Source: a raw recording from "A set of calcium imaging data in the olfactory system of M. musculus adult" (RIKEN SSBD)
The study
In vivo two-photon GCaMP imaging of the adult mouse olfactory system, from sensory neurons to mitral/tufted cells, comparing activity during nasal airflow (natural breathing, artificial sniffing or continuous flow) and during odors at several dilutions.

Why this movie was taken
It is one trial of a series with benzaldehyde or valeraldehyde under periodic or continuous airflow; it was not chosen for what it shows and may be uneventful. This trial is labelled benzaldehyde 1:100 with periodic airflow, one artificial sniff per 0.6 s (both inferred). The signal is from mitral/tufted cells, probably dendrites in glomeruli (inferred; GCaMP variant not recorded). Both panels show the same 509 x 24 µm strip, 0.66 µm per pixel. Top: fluorescence in gray, lightly smoothed. Bottom: dF/F against the mean of 47-52 s, 4 µm blur: black no change, red +30%, yellow +80%, white +150% or more, blue -25%, cyan -50%. 207 frames, 0.106 s apart, each the mean of 3 scans, cover 47.0-68.8 s of a 76 s recording. Odor onset is not recorded; about 54 s is inferred from other trials. No motion or bleaching correction, so movement or focus shifts can look like signal.

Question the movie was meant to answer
Does mitral/tufted cell calcium change during odor delivery with periodic airflow, and if so when, where and in which direction?

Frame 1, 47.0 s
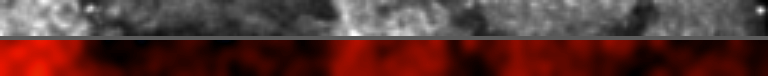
Mitral and tufted cells are the output neurons of the olfactory bulb. Each sends an apical dendrite into one glomerulus, where its tuft collects glutamate from sensory axons that all express the same odorant receptor, while periglomerular and short-axon cells shape that input, partly by inhibition. The strip probably crosses several such glomeruli: patches of GCaMP-filled neuropil roughly 70–100 µm wide, parted by darker gaps that are likely glomerular borders, cell bodies or vessels. GCaMP reports calcium entering the dendrites with spikes and synaptic drive, smoothed over tenths of a second.

In other work, airflow alone can drive the bulb, because many sensory neurons respond to mechanical pressure as well as odor. Here benzaldehyde will be added to the pulsed flow, testing whether it raises, lowers or retimes that rhythm in each glomerulus.

Before the inferred odor onset, the tufts are already active. Calcium stands about 30% above its baseline mean in the glomerulus at one end of the strip, less in the central one, weakly in the next, and near the mean in the dim stretch between. This patchiness fits the crest of a sniff-driven response, though spontaneous activity or a focus shift could also give it; one frame cannot show a rhythm.

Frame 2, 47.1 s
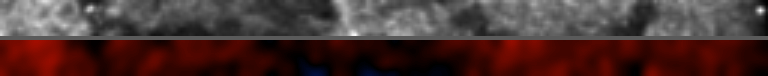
The glomeruli do not move together over this tenth of a second. Calcium in the central one drops from about 15% above its mean to near the mean, and the end glomerulus slips from about +26% to +14%. Its neighbours on the far side hold or gain slightly, as does the dim stretch between the end and central glomeruli.

The central tufts are probably leaving the peak of a sniff response while the others are still near theirs. Such phase differences are known from other work, where receptor input and local inhibition set each glomerulus's timing within the sniff. The fall is not too fast for GCaMP: the reference is the mean of many seconds, not rest, so reaching it means losing only about a tenth of the fluorescence. The tissue also keeps its place between the two frames, so sideways movement is a poor explanation, though a small focus change cannot be ruled out from one step. Only repetition every 0.6 s would establish a sniff rhythm.

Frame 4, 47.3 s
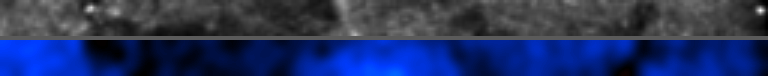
The mitral and tufted cell tufts now fall together into a calcium trough, in a staggered order. The central glomerulus leads and is already about 15% below its mean a tenth of a second before the end glomerulus completes its drop, from roughly +25% at the start to about −25%. The two glomeruli on the far side pass through baseline and then sink more mildly. The dim stretch holds some raised signal longest and falls least.

Bright puncta and dark borders keep their place while the neuropil dims, so sideways movement or a large focus shift is unlikely. The central glomerulus was probably starting this decline first.

Sensory input has probably paused between airflow pulses, perhaps helped by periglomerular inhibition, while calcium is cleared from the dendrites. Because the reference mean includes peaks, a value below it need not mean suppression below rest. Recovery within the next few tenths of a second would support a sniff cycle.

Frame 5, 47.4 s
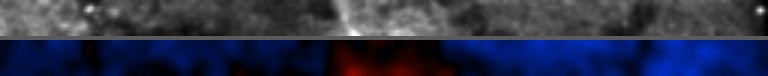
The central glomerulus is the first to recover, so the tufts now separate by phase. Its mitral and tufted dendrites go from about 25–30% below their mean to slightly above it within a tenth of a second, while the end glomerulus regains only part of its loss. On the far side, the nearer glomerulus stays low and the farthest is still sinking, so the shared trough I described was only a brief overlap of staggered cycles.

The next airflow pulse has probably reached the sensory axons feeding the central glomerulus, whose glutamate, perhaps amplified by external tufted cells, quickly reopens calcium entry. A rise this fast is easier for GCaMP to follow than a fall. The rebound stops sharply at the glomerulus's border while the farthest one dims, which argues against a uniform focus shift, though local tissue movement remains possible.

The central glomerulus led the fall and now leads the rise, as expected of an early-phase unit. A trough about 0.3 s after high signal fits a 0.6 s sniff, but one cycle cannot prove it.

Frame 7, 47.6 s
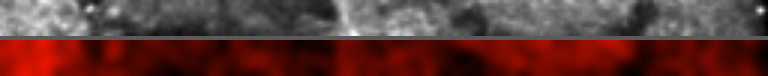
The strip has now gone through one full cycle of calcium, with the glomeruli refilling in a fixed order. The central tufts, first to recover, peak at roughly +15% about a tenth of a second after their rebound and are already slipping. The end glomerulus jumps from below its mean to about +20–25% and holds. On the far side, the nearer glomerulus climbs in two steps to about +15%, while the farthest only reaches baseline before rising to a little over +10%.

This is the order in which they fell, and the end glomerulus is high again about 0.6 s after the first frame. That strengthens the case for a sniff-locked rhythm, though a second cycle is needed. Each glomerulus's phase probably reflects how soon its receptor input responds to the airflow pulse and how quickly periglomerular inhibition truncates it. The weaker rise in the dim stretch could be sparser dendrites or out-of-focus light; with borders staying put, movement alone explains this staggering poorly.

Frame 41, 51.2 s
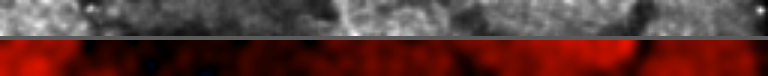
The mitral and tufted tufts are still cycling in a stable, staggered rhythm, with no lasting change in calcium level. About six 0.6 s sniffs fit between these frames, and the pattern returns nearly to its earlier state: all four glomeruli are again above their means. The rhythm therefore probably follows the artificial sniffs, although the airflow itself is not recorded.

The phase differences have held. The central glomerulus recovers first and is already slipping from its peak, while its far-side neighbours are still climbing and the farthest fell last. The dim stretch recovers late and weakly. The end glomerulus swings most, from roughly −32% to +20%. Averaged over these sniffs, the central tufts rise and fall about 0.03 s before the end ones, which precede the neighbour by about 0.04 s and the farthest by about 0.07 s. Leads this short can look like ties in a single cycle.

Receptor drive and local inhibition probably reset each tuft on every pulse. This is the pre-odor baseline: airflow-like modulation that benzaldehyde must alter to show an effect.

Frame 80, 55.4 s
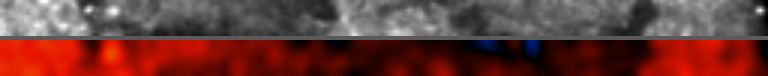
Benzaldehyde has probably reached the epithelium, because one glomerulus now responds far beyond its airflow rhythm. At 54.4–54.7 s all glomeruli first sit in one prolonged trough, probably a gap in airflow as the odor line switches. From 54.8 s, in the half of the dim stretch beside the end glomerulus, mitral and tufted tufts climb from near their mean to about +50% by 55.0 s, then fall back to roughly +25% without a trough. The response stops at sharp edges about 75 µm apart, so this is a glomerulus of its own, not just sparse dendrites or out-of-focus light. A soma-sized spot beside it brightens in step, perhaps a tufted cell. The tissue shifts by less than half a micrometre and a neighbouring spot brightens slightly just before the response, too little and too early to explain it. Its receptors probably bind benzaldehyde.

The others keep cycling but change differently. The central glomerulus, formerly first to recover, now lags the end and farthest ones by about 0.2 s, and its far-side neighbour barely exceeds its mean, while the end and farthest crests grow. Lateral inhibition through short-axon and periglomerular cells could delay or weaken some tufts, but altered receptor input could too. Later sniffs must confirm this.

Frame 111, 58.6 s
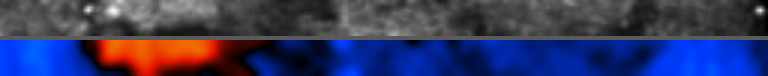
The odor response has become selective. One glomerulus stays excited at every sniff while the others, after brief extra excitation, have sunk. Mitral and tufted tufts in the benzaldehyde-responsive glomerulus swing from about +45% down to +8% and back within 0.6 s, so each pulse still drives them, on top of raised calcium.

The farthest glomerulus drops fastest: after crests of about +24% at 55.3–55.4 s it is below its mean by 55.7 s and stays there. The end glomerulus loses its crest sniff by sniff, from +40% to about −5%. The central one peaks twice, near +15% and +25%, then slides to between −10% and −27% as its rhythm shrinks. The neighbour now crests just below its mean. The whole cycle has shifted down and its swing narrowed; the farthest also reaches deeper troughs, about −34% against −20% before odor. Periglomerular and short-axon cells recruited by the odor could shunt these tufts, but weaker receptor input (antagonism or adaptation) would fit the gradual losses as well. One glomerulus rises while the tissue hardly moves, so drift or bleaching is a poor explanation.

The central glomerulus bottoms out as the end one crests, about 0.2 s later than the others, supporting the suspected odor-induced delay.

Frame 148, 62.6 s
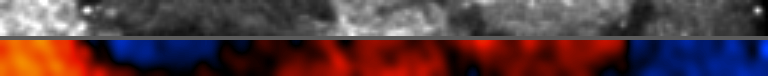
The odor pattern has inverted within about one sniff: the benzaldehyde-responsive glomerulus has gone quiet and most of the suppressed glomeruli are driven again. Until 60.5 s suppression was still deepening, with the central glomerulus near −30% and almost without rhythm. The responder then gives one prolonged last pulse, and at 60.6–60.8 s the end glomerulus jumps to about +50% and the central one and its neighbour to +25%. By 61.2 s the responder is below its mean, and it stays about 10–20% below with little sniff modulation; the soma-sized spot beside it has dimmed too. The end glomerulus now swings from about −10% to +45%, beyond its pre-odor range, while the central one and its neighbour cycle between roughly −20% and +16%.

Benzaldehyde has probably cleared from about 60.5 s, though its offset is not recorded. Release from lateral inhibition or receptor antagonism could produce the rebound, while adapted receptors, lingering feedback inhibition or after-hyperpolarization could silence the responder. The tissue jumps sideways by about a micrometre at 60.4 s, perhaps with a slight change of focus, but opposite changes filling whole glomeruli are hard to get from so small a shift.

The central tufts again recover early, so their odor-induced delay has reversed. The farthest glomerulus misses the rebound, still near −30% at 60.7 s; it then climbs until it barely reaches its mean, cresting about a tenth of a second after its neighbour.

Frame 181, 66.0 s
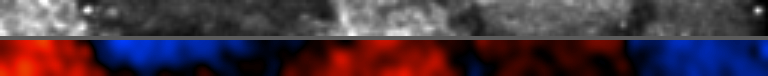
The circuit stays in a persistent post-odor state that fades only slowly. After another five or six sniffs, mitral and tufted tufts in the formerly benzaldehyde-excited glomerulus still sit about 12–24% below their mean, rising only slightly with each pulse, about a third of their pre-odor swing. The end glomerulus still swings high, from roughly −15% to +40%. The central glomerulus and its far-side neighbour also keep their sniff-driven cycles.

The pre-odor order has largely returned: central and end tufts refill first, then the neighbour, then the farthest. That last glomerulus has partly recovered, cresting just above its mean. Being last is its normal place, but it now trails the end glomerulus by about 0.1 s instead of 0.07 s, so a small delay may remain.

Silence lasting several seconds in the responder probably reflects adapted sensory neurons; in other work, reduced bulb responses after a much longer, 30 s odor were traced to the periphery (PMC4585128). Airflow responses are thought to share the cAMP cascade used for odors, so desensitization could remove both. Long-lasting local inhibition remains possible. The enlarged end response may be continuing disinhibition, although a slow change in focus or airflow cannot be excluded.

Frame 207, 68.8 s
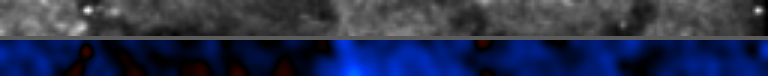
The circuit is edging back toward its pre-odor state. Mitral and tufted tufts in the benzaldehyde-responsive glomerulus now range from about −15% to just below their mean, a partial recovery, and a small rhythm has returned. It is out of step with the end glomerulus, lowest as that one surges and cresting about 0.2 s after it, where before odor the delay was about 0.09 s. During odor its crests came similarly late, so a weak, slow receptor input explains the timing without extra inhibition; inhibition recruited by active neighbours at each pulse remains possible.

The end glomerulus still swings most, but its crest has eased to about +35%, as fading disinhibition would predict. The usual order holds: end and central tufts refill first, the neighbour peaks a tenth of a second later, and the farthest crests last, just above its mean. The frame at 68.8 s catches the shared fall toward the next trough, not a new suppression.

In this trial, then, benzaldehyde probably excited one glomerulus throughout, excited others briefly before suppressing their sniff responses, and left a slowly fading after-effect.

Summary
Mitral and tufted cell tufts collect sensory input in separate glomeruli, where local interneurons can restrain them. Before odor, airflow pulses probably drove these tufts: calcium rose and fell every 0.6 s in a steady order, central glomerulus first, then the end one, its neighbour and the farthest.

At 54.4–54.7 s all glomeruli shared one prolonged trough, probably a gap in airflow. From 54.8 s, probably as benzaldehyde arrived, one previously dim glomerulus rose to about +50% by 55.0 s and followed every sniff until about 60.7 s. The other glomeruli were at most excited for the first few sniffs. The farthest fell below its mean from 55.7 s; the end and central ones faded over about 2 s. Lateral inhibition or altered receptor input could explain this.

At 60.5–61.2 s the pattern inverted: the responder fell below its mean while the end glomerulus overshot to +50%. The farthest recovered only from about 61.4 s. Responder and end glomerulus were drifting back by 68.8 s, when the strip was falling toward a sniff trough.

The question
Yes: calcium changes, in both directions. It rises in one glomerulus between the end and central ones from 54.8 s to about 61 s, still sniff-modulated. The other four lose height and swing, the farthest from 55.7 s with troughs near −34% against −20% before, the central one until its rhythm almost vanishes at 59–60.5 s. After 60.5 s the signs reverse in the responder and the end glomerulus.

A second benzaldehyde trial with the same airflow shows the same main changes: responder excited then silent, farthest excited then suppressed, end glomerulus overshooting. With valeraldehyde the end glomerulus is instead strongly excited and does not overshoot afterwards, so the pattern depends on the odor. The movie answers clearly when, where and in which direction; odor timing and airflow are unrecorded. The tissue also shifts by about half a micrometre near 54.4 s and a micrometre near 60.4 s, too little to explain opposite changes in whole glomeruli.

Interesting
1. The farthest glomerulus is excited for two sniffs, then suppressed for about six seconds. Receptor input may arrive before inhibition builds, or the receptors may quickly adapt or be antagonized. The sequence is clear and repeats in the second trial; its cause is uncertain. Imaging sensory axon terminals, with and without local GABA receptor block, would separate these.

2. The responder stays below its mean with little sniff modulation after the others regain theirs, through 68.8 s. Adapted sensory neurons could lose odor and airflow responses together; lasting inhibition is an alternative. The effect repeats in the second trial, but the cause is open. Imaging axon terminals while varying odor duration and dilution would test this.

3. The end glomerulus overshoots to +45–50% at 60.7–62.6 s, beyond its pre-odor peaks, then eases to +35%. This could be disinhibition, receptor rebound or a true odor-off response. A similar tissue shift in the valeraldehyde trial brought no overshoot, so movement alone is unlikely; the mechanism remains uncertain. Blank trials, recorded airflow and a calcium-insensitive reference fluorophore would test it.

